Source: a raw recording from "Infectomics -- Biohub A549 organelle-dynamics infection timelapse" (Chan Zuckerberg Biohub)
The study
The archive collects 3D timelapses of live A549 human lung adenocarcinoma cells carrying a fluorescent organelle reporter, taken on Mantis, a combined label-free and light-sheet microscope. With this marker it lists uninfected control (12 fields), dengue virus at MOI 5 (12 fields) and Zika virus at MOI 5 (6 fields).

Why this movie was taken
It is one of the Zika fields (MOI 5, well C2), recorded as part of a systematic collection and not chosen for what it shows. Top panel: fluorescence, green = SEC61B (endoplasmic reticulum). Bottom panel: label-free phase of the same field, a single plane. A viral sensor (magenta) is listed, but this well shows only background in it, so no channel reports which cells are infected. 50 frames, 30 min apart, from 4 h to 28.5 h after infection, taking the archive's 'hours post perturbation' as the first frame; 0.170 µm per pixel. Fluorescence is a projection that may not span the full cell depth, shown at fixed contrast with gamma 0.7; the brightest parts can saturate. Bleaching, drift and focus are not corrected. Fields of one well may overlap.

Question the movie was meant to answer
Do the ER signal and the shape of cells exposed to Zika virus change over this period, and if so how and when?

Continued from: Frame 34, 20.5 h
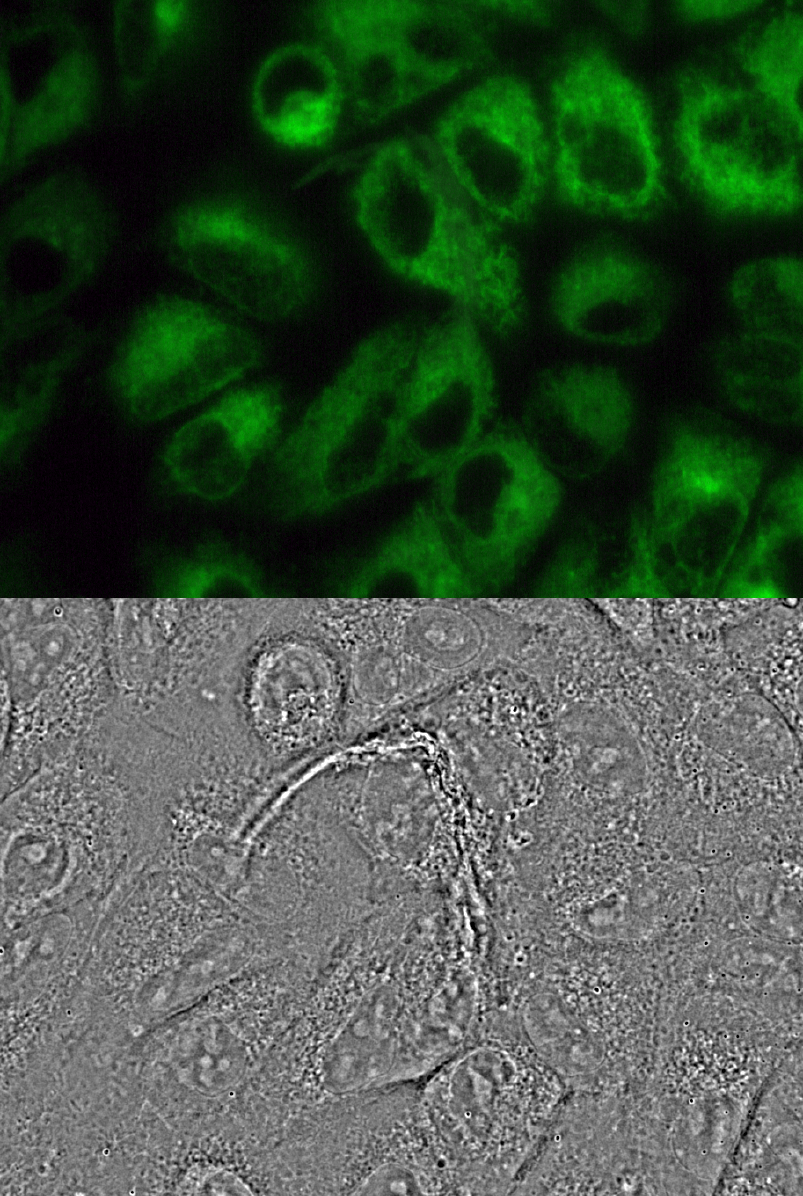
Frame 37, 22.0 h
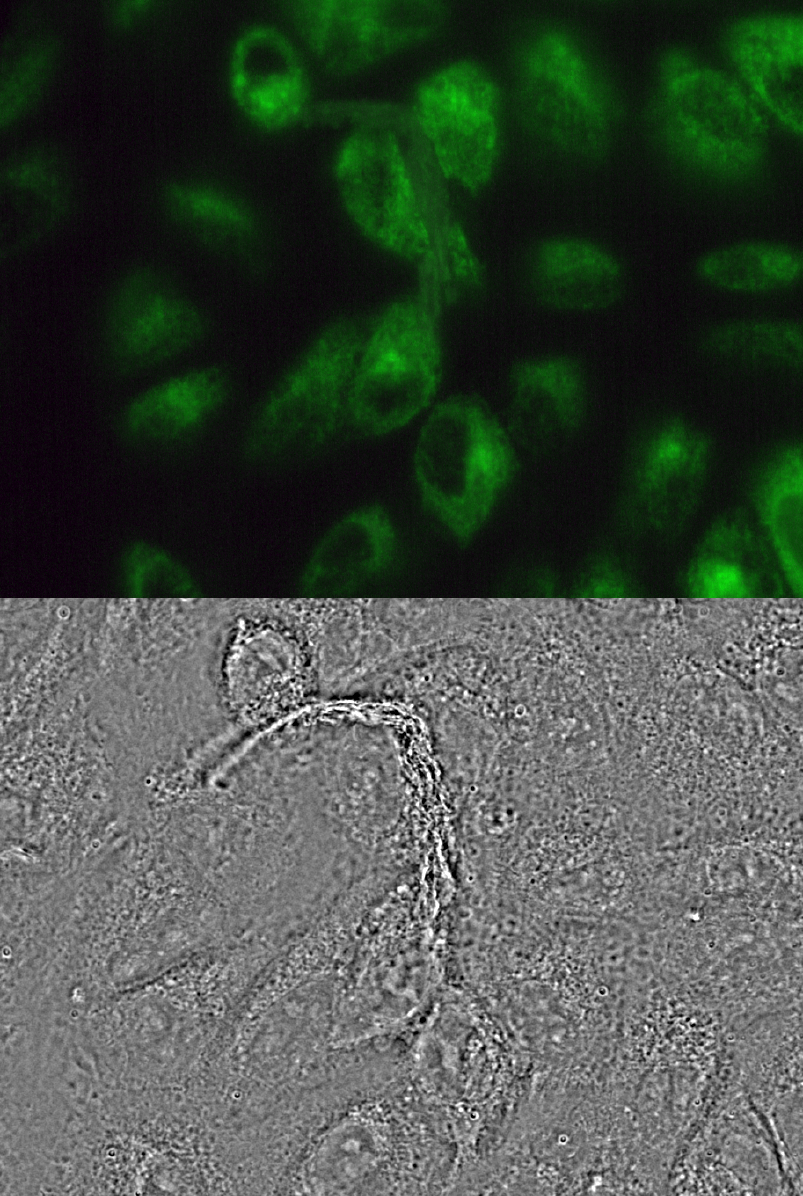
No cell clearly enters or leaves mitosis between 20.5 and 22 h, but dense juxtanuclear ER is now visible in more than one cell. The lower-right cell keeps its bright SEC61B patch, now about 7 h old. By 21 h, the cell below the strand's lower end shows a brighter ER mass beside its indented nucleus, and by 21.5 h the neighbour above it has a patch over its nuclear space. Zika-driven clustering is possible. However, most cells narrow, dim and lose nuclear outlines together while the strand stays sharp in phase, so the focal plane has probably climbed, exposing ER stacked in the thick cell centre. The timing is therefore uncertain, and the dimming is not evidence of ER loss.

The presumed top daughter is still compact about 8.5 h after it appeared, its ER massed beside a smaller-looking nuclear space. That prolonged failure to spread suggests stress more than simple delay, but not its cause.

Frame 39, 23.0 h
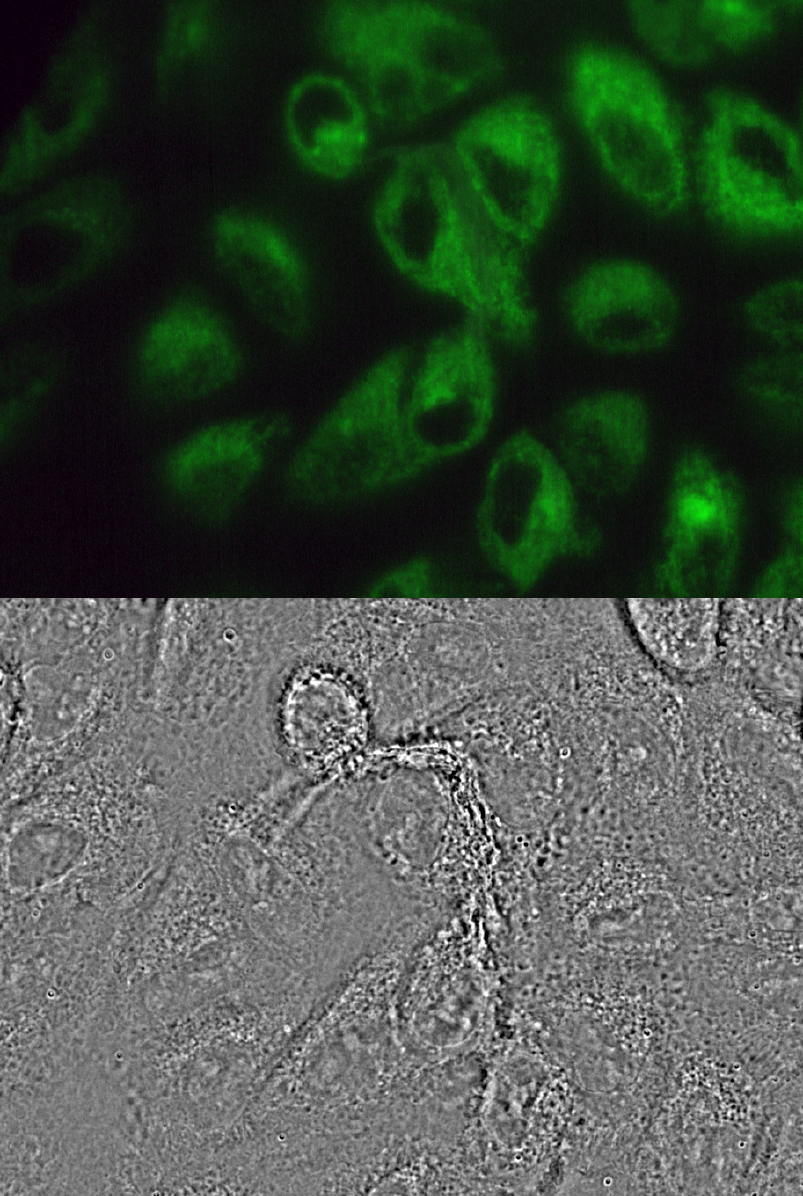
Refocusing at 23 h tests the ER clustering seen at 22 h and gives a mixed answer. Broad cell bodies and clear nuclear spaces return together across the field, so the earlier narrowing was not ER collapse. In the cell under the strand's lower end, the bright patch over the nucleus resolves into a broader SEC61B-labelled mass denting one side of a rounded nuclear space, consistent with stacked ER seen from a higher plane. Its lower neighbour keeps ER massed beside a smoother oval nucleus. A cell at the lower right, by contrast, keeps a compact patch roughly 5 µm across at all three time points. That juxtanuclear density is probably real, but ordinary organelle crowding explains it as well as Zika remodelling. The brighter patch at the bottom edge has been carried out of view by field drift.

A cell at the upper right edge now shows the sharp border of a rounded cell, from 22.5 h; mitosis or stress could cause this. The presumed top daughter is still rounded after 9.5 h. Its thin ER shell and bright indenting mass persist, so it is neither spreading nor visibly disintegrating.

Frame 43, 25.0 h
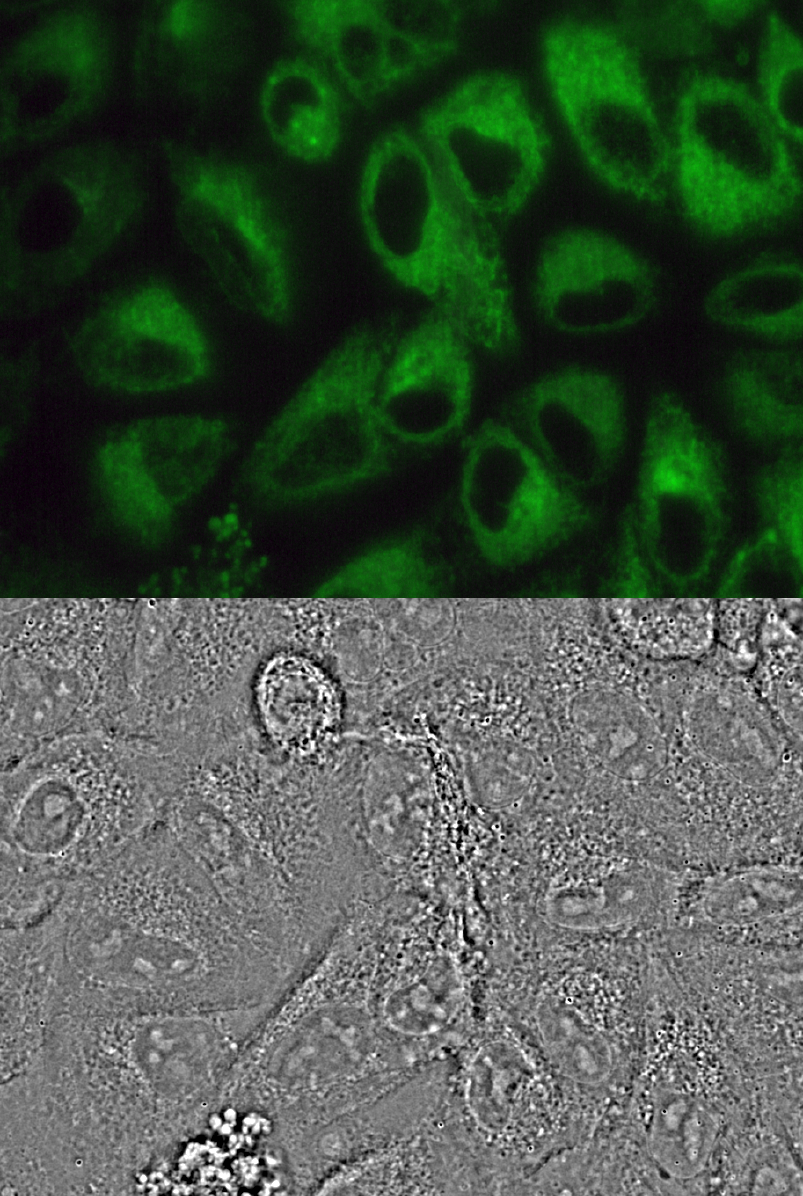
Between 24 and 25 h many cells, in steady focus, hold their SEC61B-labelled ER massed on one side of a flattened or indented nucleus. The layout is widespread but not new. About six in ten measurable nuclei have clearly one-sided ER at 23 to 25 h, against half at 4 to 8.5 h, and uninfected fields of the same experiment reach about four to five in ten at this age. Ordinary polarity or crowding can therefore produce it, and no channel marks infection. The lower-right cell keeps its patch beside the nucleus in this sharper view, with a core still about 5 µm across inside broader reticular ER, so it is not just an effect of blur.

A cluster of small, phase-bright spheres reaches the lower edge by 24.5 h and persists at 25 h. Its bead-like ER-reporter signal suggests fragments of a dead cell, although autofluorescence is possible. Its breakup was not seen, so debris may have drifted in, and a Zika cause cannot be assigned.

In the upper multilobed cell, ER rings match rounded bodies with nucleoli, strengthening the nuclear-lobe reading. The presumed top daughter remains compact at 11.5 h, and the upper-right cell is still round. No division is clear.

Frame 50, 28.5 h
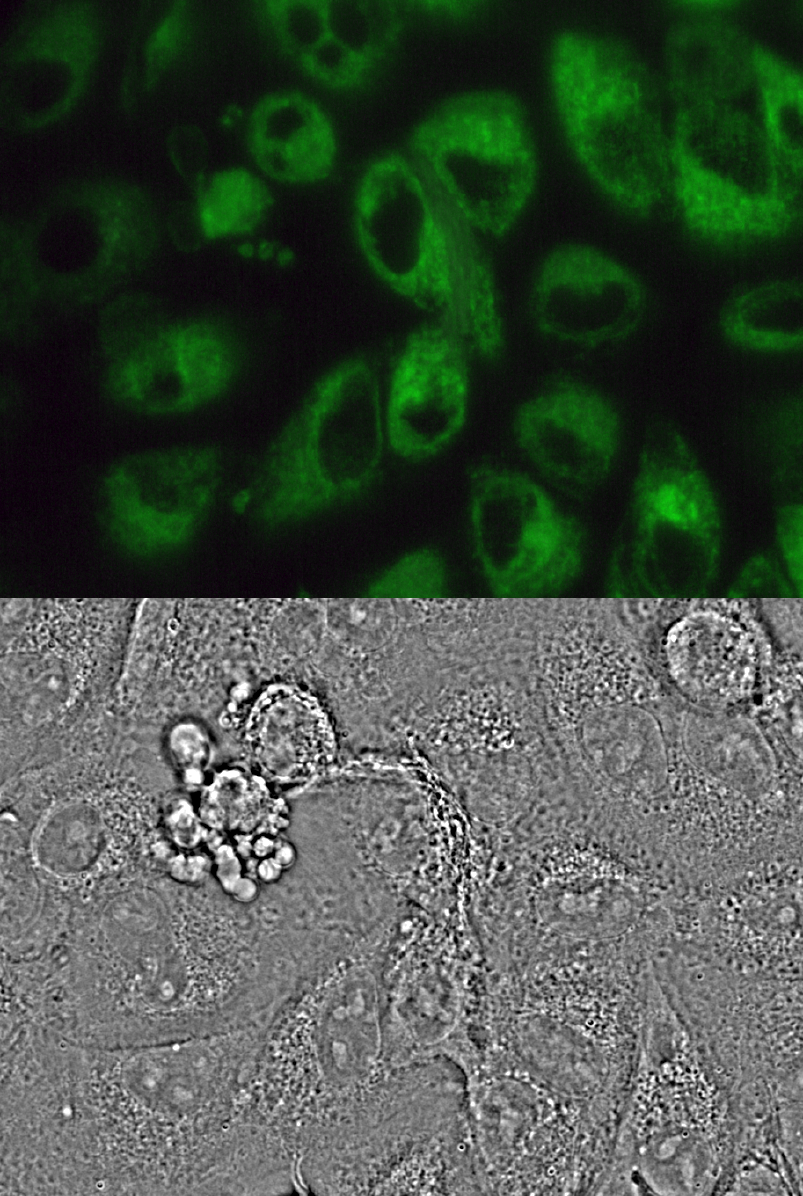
The elongated cell to the left of the strand has probably died by apoptosis-like blebbing, the first death this movie catches as it happens. It was still spread at 28.0 h. By 28.5 h its flat body is gone, and beside its old position is a shrunken, bright ER mass with no clear nuclear space, surrounded by phase-bright blebs with little SEC61B signal. Cortical contraction probably pushed out the blebs while ER packed into the core. The resemblance strengthens the reading of the earlier bead cluster as dead-cell fragments.

The upper of the two lower-left sisters reshapes its nuclear region. Its single flattened nuclear space at 25 h gives way by 26.5 h to a dim, thin-rimmed compartment and a small dark space about 6 µm wide inside thick ER, holding a phase-bright body. Folding of the nucleus or a vacuole are both possible, and focus contributes.

The lower-right cell's ER patch persists at about 5 µm, and around 26 to 27 h it encircles a small dark space, perhaps a vacuole or a Golgi-centrosome region. The presumed top daughter is still rounded at 15 h, and the upper-right cell after about 6 h, too long for ordinary mitosis. Stress is thus clearer late on, but these few cells do not establish a Zika effect without an infection marker.

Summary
The ER runs from the nuclear envelope to peripheral tubules, and Zika is known to replicate on its membranes. Through 18.5 h, division drove most of the clear ER changes. About ten cells divided, some only probably, between 4 and 18.5 h. SEC61B-labelled ER was excluded from the chromosomes, shared between daughters and rebuilt around swelling nuclei. Rounding and cleavage usually took an hour or less, while nuclear rounding and re-spreading took up to several hours. A presumed daughter seen at 13.5 h never spread. From about 15 h one cell at the lower right, itself born in the division at 11 h, held a dense juxtanuclear ER patch about 5 µm across, which lasted to 28.5 h without growing. Many cells had ER massed beside indented nuclei at 25 h, as about half had at the start. I noted no clear division after 18.5 h. A cell at the upper right was round from 22.5 h, and between 28.0 and 28.5 h one cell shrank and blebbed, probably by apoptosis. Most cells stayed spread, with recognisable nuclei.

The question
Partly. ER layout and cell shape do change, but a Zika effect is not shown. Changes up to 18.5 h mostly follow mitosis (4.0–4.5, 7.0–7.5 and 15.5–16.5 h). Candidates for infection are the lower-right patch (15 to 28.5 h), prolonged rounding (13.5–28.5 h) and one death (28.5 h). In Zika-infected HeLa cells, perinuclear ER compartments rise from 16 h [PMC10754076], so the patch's timing fits, but bright ER patches did not become commoner across this field. One-sided ER was common from the start: clear around 50% of measurable nuclei at 4–8.5 h and 61% at 26–28.5 h. Three uninfected fields from one well went from 22–46% to 19–33%, a late difference too uncertain to assign to virus. Uninfected cells also show indented nuclei and daughters that stay round for hours. Brightness cannot be read as ER amount, because focus shifts (7.0, 20 and 22 h) and bleaching alter it. Infection status is unknown.

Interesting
1. A presumed daughter stayed compact for 15 h with ER indenting its nucleus. It might have failed to re-adhere, left mitosis without dividing, or be dying slowly. In an uninfected field two daughters also stayed round for about 4 h, so slow spreading alone is not viral. The persistence is certain, but its origin and cause are not. Adhesion, cell-cycle and caspase reporters with viral staining would separate these.

2. After several divisions, the nucleus sat toward the sister and ER massed opposite, then some nuclei moved, one to the cell's flank. Centrosome or microtubule reorganisation probably drives this. I am fairly confident of the pattern. Tubulin and centrosome markers, with nocodazole added after division, would test it; the pattern also warns that one-sided ER can mimic viral clustering.

3. Divisions were frequent until 18.5 h, with none clear afterwards. Uninfected fields kept dividing late, but so did another field of this Zika well, with divisions near 23 and 26.5 h. The stop is therefore not shared by the whole well, and crowding or chance in a small field may explain it. That other field also held dying cells from about 22.5 h, while I saw no clear fragmentation after 18.5 h in the three uninfected fields. Counting mitoses and deaths in all fields, with a FUCCI reporter and infection staining, would test both.

